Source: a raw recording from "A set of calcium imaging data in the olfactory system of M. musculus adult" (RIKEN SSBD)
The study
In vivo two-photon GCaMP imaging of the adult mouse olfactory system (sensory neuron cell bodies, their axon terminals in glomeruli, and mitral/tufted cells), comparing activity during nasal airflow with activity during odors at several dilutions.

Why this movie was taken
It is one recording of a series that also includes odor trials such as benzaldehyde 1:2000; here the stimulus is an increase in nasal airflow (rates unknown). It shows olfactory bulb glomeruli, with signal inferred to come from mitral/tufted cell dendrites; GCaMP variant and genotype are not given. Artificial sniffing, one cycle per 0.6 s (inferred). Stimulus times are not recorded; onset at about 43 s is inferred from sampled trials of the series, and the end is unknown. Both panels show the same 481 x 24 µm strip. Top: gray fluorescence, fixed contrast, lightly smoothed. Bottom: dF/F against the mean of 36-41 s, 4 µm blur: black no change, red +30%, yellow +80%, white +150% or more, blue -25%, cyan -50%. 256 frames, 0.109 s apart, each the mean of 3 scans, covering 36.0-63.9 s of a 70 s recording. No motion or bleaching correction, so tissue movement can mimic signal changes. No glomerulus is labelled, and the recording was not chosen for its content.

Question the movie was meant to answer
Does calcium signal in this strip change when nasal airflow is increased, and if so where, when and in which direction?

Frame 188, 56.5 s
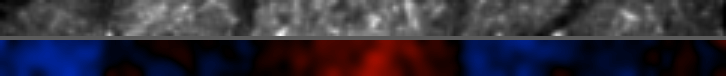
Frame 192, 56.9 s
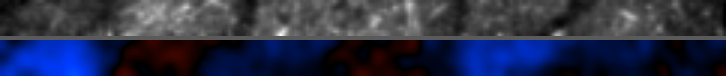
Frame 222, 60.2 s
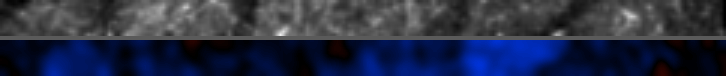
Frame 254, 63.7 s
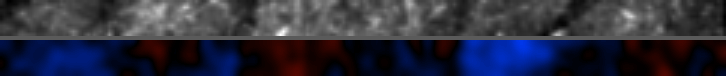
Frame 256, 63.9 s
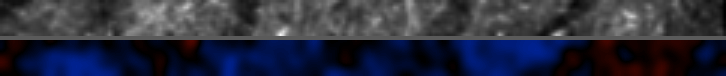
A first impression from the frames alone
Calcium stays below baseline for at least 7 s after excitation ends, only in the two strongest responders, and the sniff rhythm shrinks there. Frames: from about 56.1 s both territories fall through their pre-stimulus mean to about -15 to -20%. The end tufts partly recover, but the strongest responder is still at -9% at 63.9 s and its sniff swing is less than half its earlier size. The near central tufts keep almost their full swing. The far-end profile and the bright neighbor's central-facing edge rose 40-45% and about 40% yet lose only a few percent, so the deficit does not simply scale with excitation. Knowledge: receptor neurons adapt, and sensory terminals are inhibited presynaptically. Inference: these glomeruli probably carry tonic, airflow-dependent drive at the resting flow, and adaptation or lasting presynaptic inhibition then removes it. The weaker dip of the same responder after a similar benzaldehyde response hints at a modality-specific after-effect. One trial of each cannot establish that.

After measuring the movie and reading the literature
Bulb glomeruli dip below rest after airflow step
In one recording from a mouse's smell centre, the two patches that brightened most during a boost of nasal airflow turned dimmer than before once the boost seemed to end, and stayed dimmer for at least 7 seconds; the cause is untested.

Untested first: there is one airflow trial, no flow record, no calcium-insensitive marker and no view of the sensory terminals. The event can be described; its cause cannot be shown here.

Sensory neurons in the nose respond to moving air as well as odor, so some bulb glomeruli may be driven at every sniff in clean air. In this movie airflow seems to rise at about 43.7 s and fall back at about 56.2 s. Two territories respond above 50%: one beyond the central glomerulus (+65%) and tufts at one end (+50%). Both fade during the step, to +9% and +3%, then drop below rest within about two seconds, to about -18% and -17%. The first is still at -14% at 63.3 s; the tufts are near -9%.

The dip is real: 2 of 2 strongest territories, with every sniff-averaged frame from 57.2 to 63.3 s below the earlier minimum, whichever baseline is used. The loss scales the territory's image, follows its border, and comes without meaningful shift. Averaging, blurring and colour scaling could not create it. But the first reader overstated exclusivity: 32 of 36 other tiles dip slightly, 2 below -5% and none below -8%. Sniff rhythm clearly shrinks in only one territory (56-65%, 5 of 5 windows). The tufts lose 25-30% (2 of 5 windows), no more than some territories with little dip.

The odor trial of the same strip gives mixed help. Three territories driven to +94 to +127% return to rest, so dimming is not an automatic consequence of activity. Yet 4 of 32 strongly odor-driven tiles do dip below -5%, and the end tufts sink to -24% late. In the strongest responder, matched peaks (+65%, +66%) are followed by -16% after airflow and -6% after odor. That suggests airflow-weighted suppression, but drift and leftover odor signal cannot be separated cleanly, and there is one trial of each.

I favour, at about 45%, adaptation of tonic air-driven input. The nearest paper opened, PMC3027679, shows that nasal airflow supplies basal drive to rat output cells; PMC8059884 links below-baseline calcium to reduced glutamate input. Neither describes, in the passages read, a deficit after a flow step. The main rival (25%) is that flow returned below its starting level. The territory that kept its rhythm cannot exclude this because it barely responds to the step; the near strip-wide small dips fit it, while the small size of dips in 12 other responsive tiles argues against a large flow deficit. Local inhibition (20%) also remains open.

The probable source paper (Iwata et al. 2017; inferred) was unreadable and may plot this trace. This is a new case of a known kind, undershoot after adaptation, worth repeating with flow logged.

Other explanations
1. Flow returned below its starting level, or its waveform changed (about 25%). For: 32 of 36 other tiles dip slightly; central B, far 600-650 and A lose some rhythm. Central A barely responds to the step, so its kept rhythm is not a flow gauge. Against: same rhythm period; 12 of 12 other responsive tiles dip only 1.4-5.5%; central C keeps its swing. Only a flow log decides.
2. Lasting presynaptic (GABA-B/D2) or other circuit inhibition specific to these glomeruli (about 20%; may coexist). For: divisive loss. Against: no dip in 3 odor-driven territories with larger responses; but odor dips do occur elsewhere (4 of 32 tiles).
3. Baseline transiently high (about 5%). Against: re-baselining to 41-43.5 s leaves -0.165 and -0.102. Tufts do wander (-0.05 to +0.07).
4. Motion, focus, bleaching, processing (about 5%). Against: alignment, multiplicative and border tests; focus change confined to territories not formally excluded.
5. Airflow-specific after-effect (the reader's hint; a claim about specificity, compatible with 1 or 2). For: strongest responder has matched peaks (0.65, 0.66) and late levels (0.09, 0.07), then -0.164 against -0.057. Against: 5 of 6 of its tiles still dip after odor; subtracting a common decline gives about 0, but that decline was taken from two territories which the odor itself excited or suppressed (central A loses 45% of its rhythm), so it is not a clean bleaching measure. End tufts reach -0.24 after odor. One trial each.

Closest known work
NEAREST: PMC3027679 (opened), rat M/T units under controlled nasal flow. Same: airflow supplies basal drive; turning it off silences most air-sensitive cells; low flow lowers firing. Differs: compares flow conditions by spikes; passages read report no deficit after a flow step and no glomerular map. Left as possibly new: the seconds-long, territory-specific undershoot after a flow step, in one trial.
PMC8059884 (opened): M/T glutamate and calcium; suppressive calcium nearly always accompanies below-baseline glutamate, OSN adaptation proposed. Differs: odor; scored to 0.5 s after offset.
PMC6397952 (opened): M/T cells signal concentration steps in either direction; adaptation proposed. Differs: odor, spikes, single sniffs.
PMC4585128 (opened): M/T glomerular habituation after 30 s odor from reduced peripheral input. Differs: later responses, not resting level.
PMC8474650 (opened): bulb contributes to odor adaptation; undershoot not found in passages read.
PMC5719977 (opened): history-dependent M/T odor processing; not airflow.
PMC7378796 (opened): sniff-locking without odor; no flow-step aftermath in passages read.
PMC3166066 (opened): respiratory modulation of some bulb units survived olfactory nerve block, a caution against reading the rhythm as purely sensory.

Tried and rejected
Rejected as sufficient: lateral drift, duplicate frames, additive offset, global bleaching, baseline choice, generic after-activity dimming (3 odor-driven territories without dip). Processing: frames average 3 scans, the lower panel has a 4 um blur and no offset subtraction. Averaging and blur can soften edges and shrink sniff amplitude, but equally before and after; they cannot make a 7 s regional fall, which the gray panel shows too. Offset changes its size, not its sign. The excerpt ends at 63.9 s of 70 s, so full recovery is unseen and duration is a lower bound; activity before 36 s is also unseen. Pre-stimulus swing or slow variability predicts dip less well (about -0.5) than peak (-0.79). Withdrawn from the first draft: that the odor leaves no deficit in the strongest responder. Script failures (ends of) were replaced by checks.

